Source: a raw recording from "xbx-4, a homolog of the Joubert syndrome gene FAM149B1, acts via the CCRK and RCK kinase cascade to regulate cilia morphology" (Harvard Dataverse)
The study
The authors film GFP-tagged XBX-4, the worm homolog of the Joubert syndrome protein FAM149B1, in sensory cilia of live C. elegans, wild type or dyf-18 mutant (DYF-18 is the worm CCRK kinase). The deposit holds movies of amphid, phasmid and AWA cilia, with kymographs and particle velocity measurements.

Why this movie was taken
It is one of many recordings made for kymographs of XBX-4 in cilia. All recordings were deposited, including ones filed as not moving or discarded, so movement should not be assumed. This one shows the tail of a dyf-18 mutant at the phasmid cilia. Grey is XBX-4::GFP (promoter and tag order inferred from the file name: xbx-4 promoter); dendrites and tissue autofluorescence may also appear. Single plane, one channel (488 nm), 512 x 512 px, 0.133 µm per pixel, 390 frames 0.301 s apart, 0 to 117.0 s. No stimulus is recorded; age, immobilisation and body orientation are unknown. Smoothed, fixed contrast with gamma 0.5 (brightest spots may clip), no bleach correction. Probably motion-aligned before deposit: shifting black edges and whole-image jumps or rotations can be artefacts.

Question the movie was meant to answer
Where is XBX-4::GFP in dyf-18 mutant phasmid cilia, and do any particles move along them, and if so how fast?

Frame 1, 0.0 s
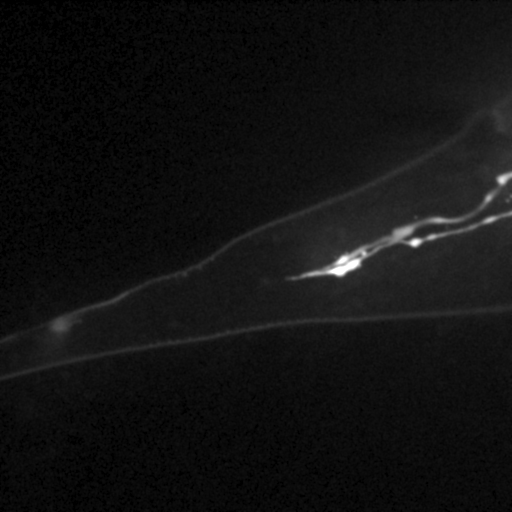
The phasmids are paired chemosensory organs in the worm's tail. On each side, the PHA and PHB neurons send dendrites posteriorly, and each dendrite ends in a cilium that reaches the environment through a pore made by glia. Intraflagellar transport (IFT) normally builds these cilia: kinesin-2 motors carry cargo toward the tip and dynein returns it. In other work, the kinase DYF-18 (CCRK), acting with DYF-5, restrains cilium length and microtubule stability and helps keep IFT components properly distributed. This recording asks where XBX-4 sits without DYF-18, and whether it travels in discrete particles.

In this mutant, XBX-4::GFP fills the dendrites and is concentrated in swellings along them. Two processes enter from the anterior side, converge, and lead to intense, possibly clipped accumulations just before a narrow extension, about 7 µm long, that tapers toward the tail tip. The simplest reading is that the accumulations lie at the dendrite endings and ciliary bases and the extension is the bundled cilia. However, the dimmer swellings upstream could instead be bases, with XBX-4 piling up inside misshapen cilia; no base or membrane marker settles this. The faint lines either side are the body edges, probably autofluorescent cuticle. A single frame cannot show transport.

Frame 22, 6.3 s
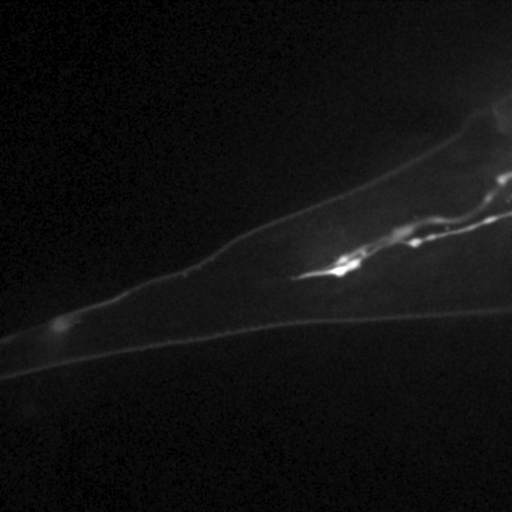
XBX-4 is already on the move in the presumed cilia, although its overall layout holds. Along the tapering extension a slightly brighter stretch leaves the side next to the accumulations and advances toward the tip, covering about 2 µm in the first 5 s, or roughly 0.4 µm/s. Its contrast is only a few percent over the steady signal, so it shows in position plotted against time rather than in single frames. It resembles anterograde IFT, but slower than the 0.75 µm/s (middle segment) and 1.2 µm/s (distal segment) reported for wild-type worm cilia [PMC3112216]. No matching return is seen.

The straighter dendrite also carries faint specks toward its ending at about 1.2 µm/s, probably motor-driven carriers delivering cargo to the ciliary base. The swellings on both dendrites keep their spacing, which fits varicosities filled with XBX-4.

Between about 4 and 6 s the extension, the accumulations and most swellings lose roughly 15 to 30% of their signal in two quick steps. The cuticle loses only a few percent, the sinuous dendrite broadens, and part of the straight shaft sharpens. The tail has therefore shifted in depth; this is neither loss of protein nor ciliary shortening.

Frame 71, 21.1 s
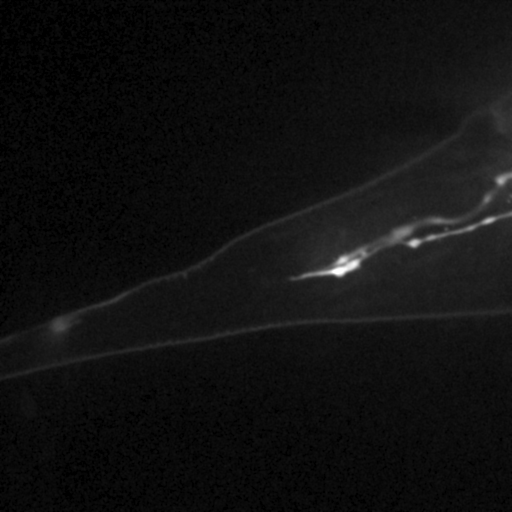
XBX-4 keeps feeding tipward through the extension while its overall pattern stays put. Slightly brighter stretches emerge next to the accumulations, near 11 s and again near 20 s, and drift toward the tip at roughly 0.3 µm/s, slowing to about 0.1 to 0.2 µm/s in the far half. The accumulations, taper and swellings persist with no net filling, so this slow delivery must be balanced by return or diffusion not resolved here, or be small beside a retained pool. The swellings could persist even with freely diffusing XBX-4, because a wider stretch of dendrite simply holds more of it.

The tracks become visible only beyond the accumulations. That fits the accumulations being the dendrite endings and ciliary bases, although their brightness could hide movement within them.

Both dendrites sit very slightly displaced relative to the accumulations, probably through tissue movement. Neuronal and cuticular signal both fade slowly, by about 5 to 10%, as bleaching would do.

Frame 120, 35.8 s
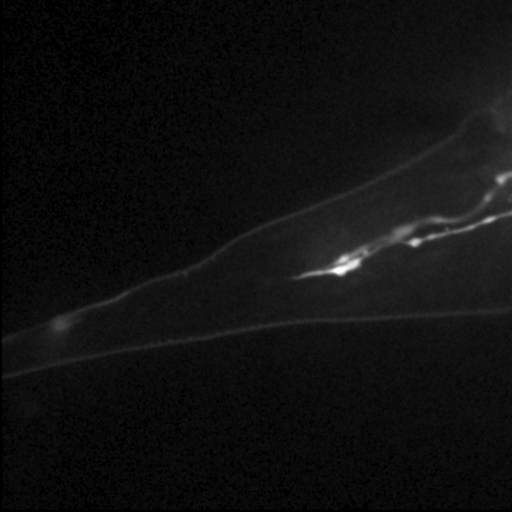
One of the clearest XBX-4 particles of the recording so far crosses much of the extension: from about 20 to 27 s it travels some 2.3 µm tipward from beside the accumulations, at about 0.33 µm/s. Another starts near 34 s. This is less than half the wild-type anterograde IFT speed, so XBX-4 enters the presumed cilium in trains without DYF-18, but slowly. No return track is seen; faint retrograde particles could be missed.

At about 33 s a second punctum separates from the faint punctum beside the straighter dendrite and begins to creep toward the cell body. The first stays in place and may be a side protrusion, a stalled vesicle or a granule. The second behaves as a small carrier leaving it, although chance overlap of two separate vesicles is possible.

Despite this traffic, the accumulations, swellings and taper stay in place, which points to a large retained pool or balanced exchange. The faint tip changes by only about 0.2 µm, within what dimming and focus would produce.

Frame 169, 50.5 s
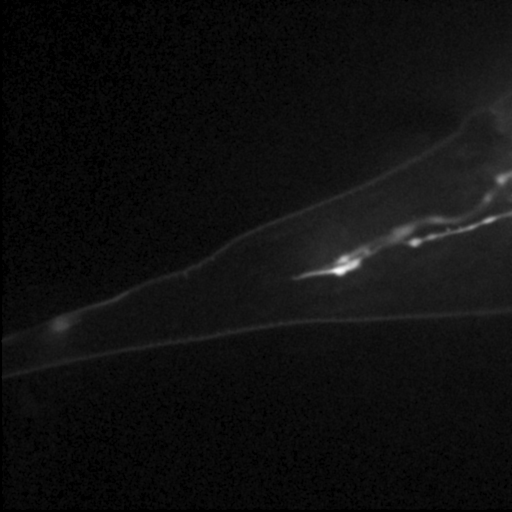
XBX-4 continues to move tipward through the presumed cilia: the particle that set out near 34 s covers about 2.3 µm by 41 s, again at roughly 0.33 µm/s, and a fainter one follows from about 43 s. Steady slow entry with no net filling still requires balanced removal or a dominant retained pool.

Beside the straighter dendrite the second punctum keeps creeping toward the cell body at about 0.08 µm/s, opening its gap from the stationary one to about 1.5 µm by 50 s. A fainter speck passes along the same dendrite in the same direction between about 39 and 45 s. Slow creep of one spot while its neighbour stays fixed is hard to explain by focus alone and suggests a carrier that is mostly paused or tethered.

Within about 1 s near 44.5 s, nearly all of the neuronal signal drops by 10 to 20% while the cuticle barely changes, and the sinuous dendrite broadens again. Another small depth shift of the tail explains this better than bleaching or sudden loss of protein; what drove it is not visible.

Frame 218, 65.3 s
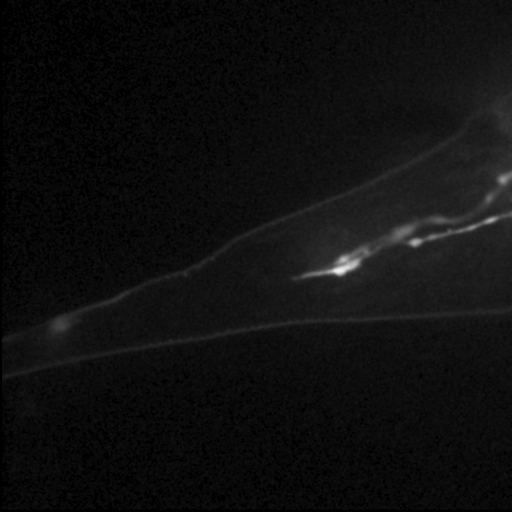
An XBX-4-bearing carrier now runs along the straighter dendrite toward the cell body. The anterior punctum, after creeping for some 17 s, breaks into a run at about 50 s and covers roughly 7 µm by 64 s. It averages 0.5 µm/s, with a slower stretch near 55 to 60 s, and leaves the view. Pauses and bursts of this kind point to motor-driven transport of a vesicle or similar carrier, not to a protrusion tilting out of focus. The other punctum stays behind, now closer to the shaft.

The presumed cilia keep receiving XBX-4: tipward particles cross from about 50 to 57 s and 59 to 65 s at around 0.3 µm/s. Accumulations, swellings and the reach of the extension hold, so traffic is going on through a stable structure that neither grows nor fills.

The upstream swellings move up to about 0.2 µm anteriorly while the accumulations stay fixed. Slight tissue stretch or tilt explains this shared shift, which is far smaller and slower than the carrier's run.

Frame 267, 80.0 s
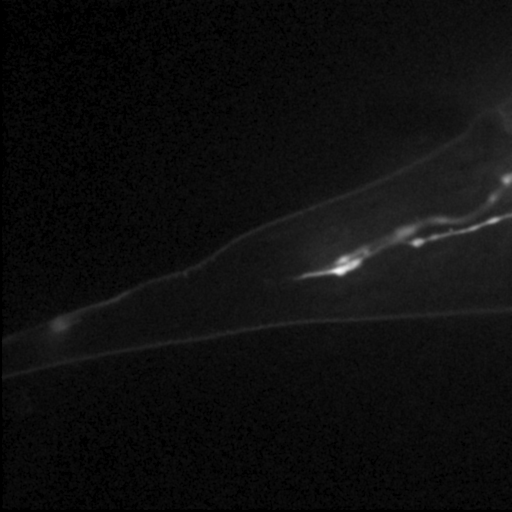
Transport along the straighter dendrite now goes the other way: from about 70 to 79 s a faint XBX-4 particle moves toward the ciliary ending, covering roughly 7 µm at 0.7 to 0.8 µm/s, and slows or stops beside the small bump on the shaft. Cargo had earlier set out toward the cell body from the same place. The bump may therefore mark a docking or pausing site, although focus could also hide a particle there.

In the presumed cilia the tipward stream is at its faintest: thin streaks can be made out, but no direction clearly dominates over these 15 s. Fewer or dimmer trains would explain this, as would lower contrast after the earlier signal loss. Accumulations, taper and swellings persist with no net transfer.

Upstream swellings on both dendrites drift about 0.4 to 0.5 µm anteriorly while the accumulations barely move. Displacement shared by two neurons and graded along them suggests slight tissue stretch or tilt, with the ciliary region steadier. The very faint patches some 3 and 5 µm beyond the bright tip have been there since the start, so they show neither growth nor cargo moving.

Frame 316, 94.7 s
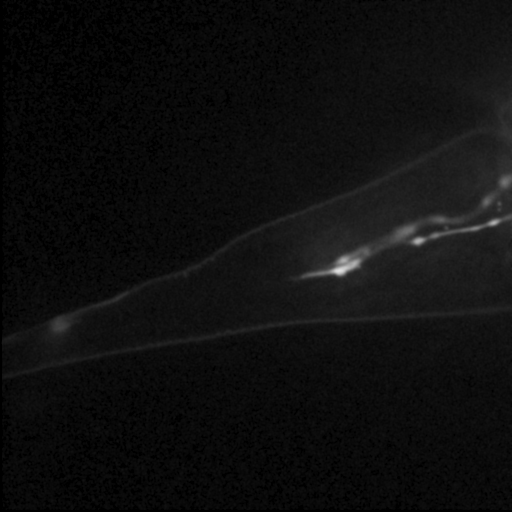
The tail tissue around the phasmid dendrites begins an abrupt contraction at about 94.5 s. The body wall beside the anterior part of the dendrites loses its outward bulge and moves in by about 2 to 3 µm within a few tenths of a second. Upstream swellings on both dendrites shift about 0.3 to 0.8 µm and some blur, while the accumulations barely move. A local muscle contraction is a likely cause, possibly around the anus during defecation, but neither muscle nor anus is identified here. The tissue was not wholly quiet beforehand: near 85 s the dendrites eased back about 0.2 to 0.3 µm toward the tail tip. From about 93 s the extension and accumulations also lose about 15% of their signal, a depth shift just before the wall moves.

Two small puncta swing into the gap between the dendrites with the movement. A similar faint pair lay farther anterior at the start, so displaced granules or vesicles explain them better than new ones. The bump on the straighter dendrite stands a little apart from its shaft, so a tethered protrusion and a nearby vesicle both remain possible.

XBX-4 again drifts mainly tipward in the presumed cilia, faintly and slowly, while the accumulations and taper persist. The dendritic displacement is mechanical and separate from that transport.

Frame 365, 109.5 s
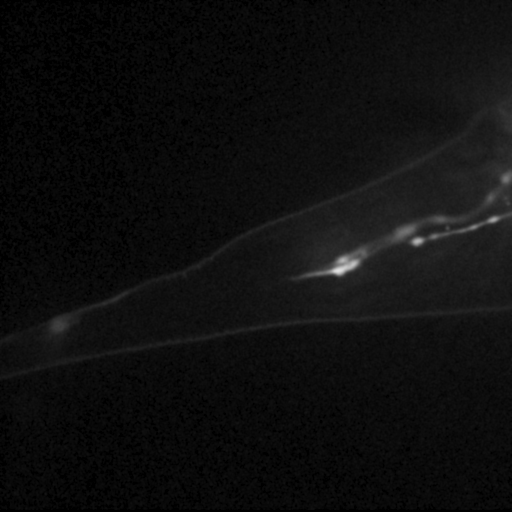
The tail wall contracts in two pulses and then recovers, which strengthens the case for muscle. It relaxes briefly at 96 s, pulls in again to nearly 5 µm from rest by about 97.5 s, and has largely swung back by 99 to 100 s, with small twitches until about 109 s. The sinuous dendrite is pushed some 0.5 µm toward its neighbour and locally stretched, then largely recovers, so it is passively deformed. An enteric or anal muscle twitch is a good guess, but expulsion is not identified. Defecation recurs about every 50 to 60 s in well-fed worms [PMC4657007]. The earlier abrupt depth shifts, near 5 and 44.5 s, precede this one by about 89 and 49 s and might be weaker bouts, though no wall contraction accompanied them.

Through the contraction XBX-4 keeps moving tipward in the presumed cilia. A bright stretch leaves the accumulations near 94.5 s and covers about 3.4 µm by 104 s, at roughly 0.35 µm/s, so ciliary transport continues while the tissue is being pulled. A particle on the straighter dendrite also moves toward the cell body at about 0.4 µm/s from 97 to 104 s. Accumulations and taper persist.

The puncta between the dendrites fade and reappear in shifted positions, consistent with granules or vesicles carried through the focal plane.

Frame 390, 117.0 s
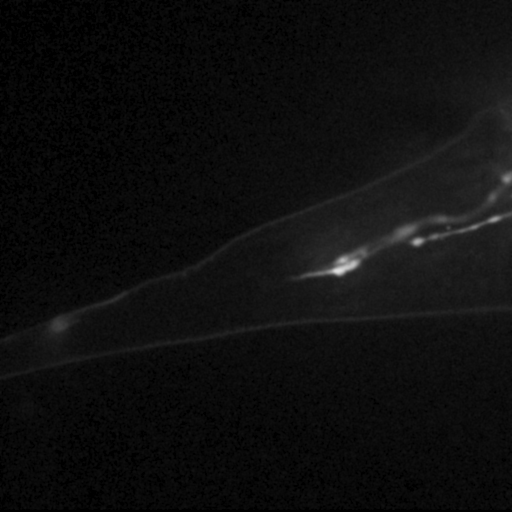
XBX-4 is still entering the presumed cilia as the recording ends: a clear particle leaves the accumulations near 110.5 s and moves about 2.5 µm tipward by 116 s, at roughly 0.45 µm/s. The tail has settled after its contraction, and XBX-4 occupies the same compartments as at the start. One upstream swelling on the sinuous dendrite eases about 0.2 µm anteriorly, while the other swellings shift by 0.1 µm or less. The puncta between the dendrites return toward the edge of view. This looks like tissue relaxing after the twitch, with the dendrite endings probably anchored by glia and cuticle.

Over 117 s, clearer tipward particles move at about 0.3 to 0.45 µm/s, slower toward the tip, and no clear return track is seen. The cilia neither fill nor empty, so entry must be balanced by faint or diffusive exit, or be minor beside a retained pool. These speeds are about half or less of wild-type anterograde IFT. Slowed motors or altered tracks without DYF-18 could explain that, but XBX-4 might also ride only part of the time. Comparison with wild-type XBX-4, measured in many animals, is needed to attribute the slowing to the mutation.

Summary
Phasmid neurons PHA and PHB send dendrites toward the tail, where their cilia sample the environment. IFT normally builds these cilia, and in other work DYF-18 helps limit their length [PMC9391949]. In this dyf-18 mutant, XBX-4::GFP fills two dendrites, is enriched in their swellings, and peaks in distal accumulations leading into a roughly 6 to 7 µm tapering extension, probably the bundled cilia. This layout persists for 117 s, yet XBX-4 is moving within it. Particles repeatedly leave the accumulations and travel tipward at about 0.3 µm/s, and small carriers run both ways along the straighter dendrite, most clearly toward the cell body from 50 to 64 s and toward the ending from 70 to 79 s. Steady form with continuing entry implies balanced exchange, a large retained pool, or both. Slow fading fits bleaching; three abrupt dimmings, near 5, 44.5 and 93.5 s, fit small depth shifts. From about 94.5 to 100 s the body wall contracts in two pulses and recovers, probably by muscle, tugging the dendrites without interrupting ciliary transport.

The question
The movie largely answers this. XBX-4 lies in dendrites, swellings, distal accumulations and the tapering extension throughout. Assigning these to ciliary base and shaft remains tentative without markers, but tracks become visible only beyond the accumulations, as expected if those are the bases, and two wild-type recordings show the same accumulation and taper. Particles do move: the clearest tracks (about 20 to 27, 34 to 41, 50 to 57, 94.5 to 104 and 110.5 to 116 s) run at about 0.3 to 0.45 µm/s, slowing to 0.1 to 0.2 µm/s in the far half. Movement is overwhelmingly tipward, although it is faintest from 65 to 80 s. No return track is evident, but faint, fast retrograde particles would be missed. Wild-type IFT runs at about 0.75 to 1.2 µm/s outward and 1.1 to 1.35 µm/s back [PMC3112216]. In the same deposit, another dyf-18 animal shows similarly slow tipward tracks and two more show weaker ones; two wild-type animals show fainter, faster tipward streaks, mostly 0.5 to 1.3 µm/s. Slowing without DYF-18 is therefore suggested, but from too few animals to establish it.

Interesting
1. XBX-4 enters cilia slowly without DYF-18. The movement is well supported, its cause is a guess: slower kinesin, altered microtubules, or XBX-4 hopping on and off trains. Two-colour imaging of XBX-4 with an IFT subunit and with each kinesin-2, in wild type and mutant, would separate these.

2. A carrier appears to leave a stationary punctum on the straighter dendrite at 33 s, creeps, then runs toward the cell body; at 79 s another arrives there from the opposite direction. The runs are clear, the idea of a docking site is not. Endosome and dendritic vesicle markers would test it.

3. The dendrite endings resist tissue movement that displaces upstream swellings, suggesting anchorage, probably by glia or cuticle. The graded displacement is fairly certain, its cause is a guess. Imaging glial and junction markers during contractions, then repeating after glial ablation, would test it.

4. Faint stationary patches lie about 3 and 5 µm beyond the bright tip throughout. They could be dim distal ciliary material or autofluorescence. Confidence is low; a ciliary membrane or tubulin marker with z-stacks would test it.

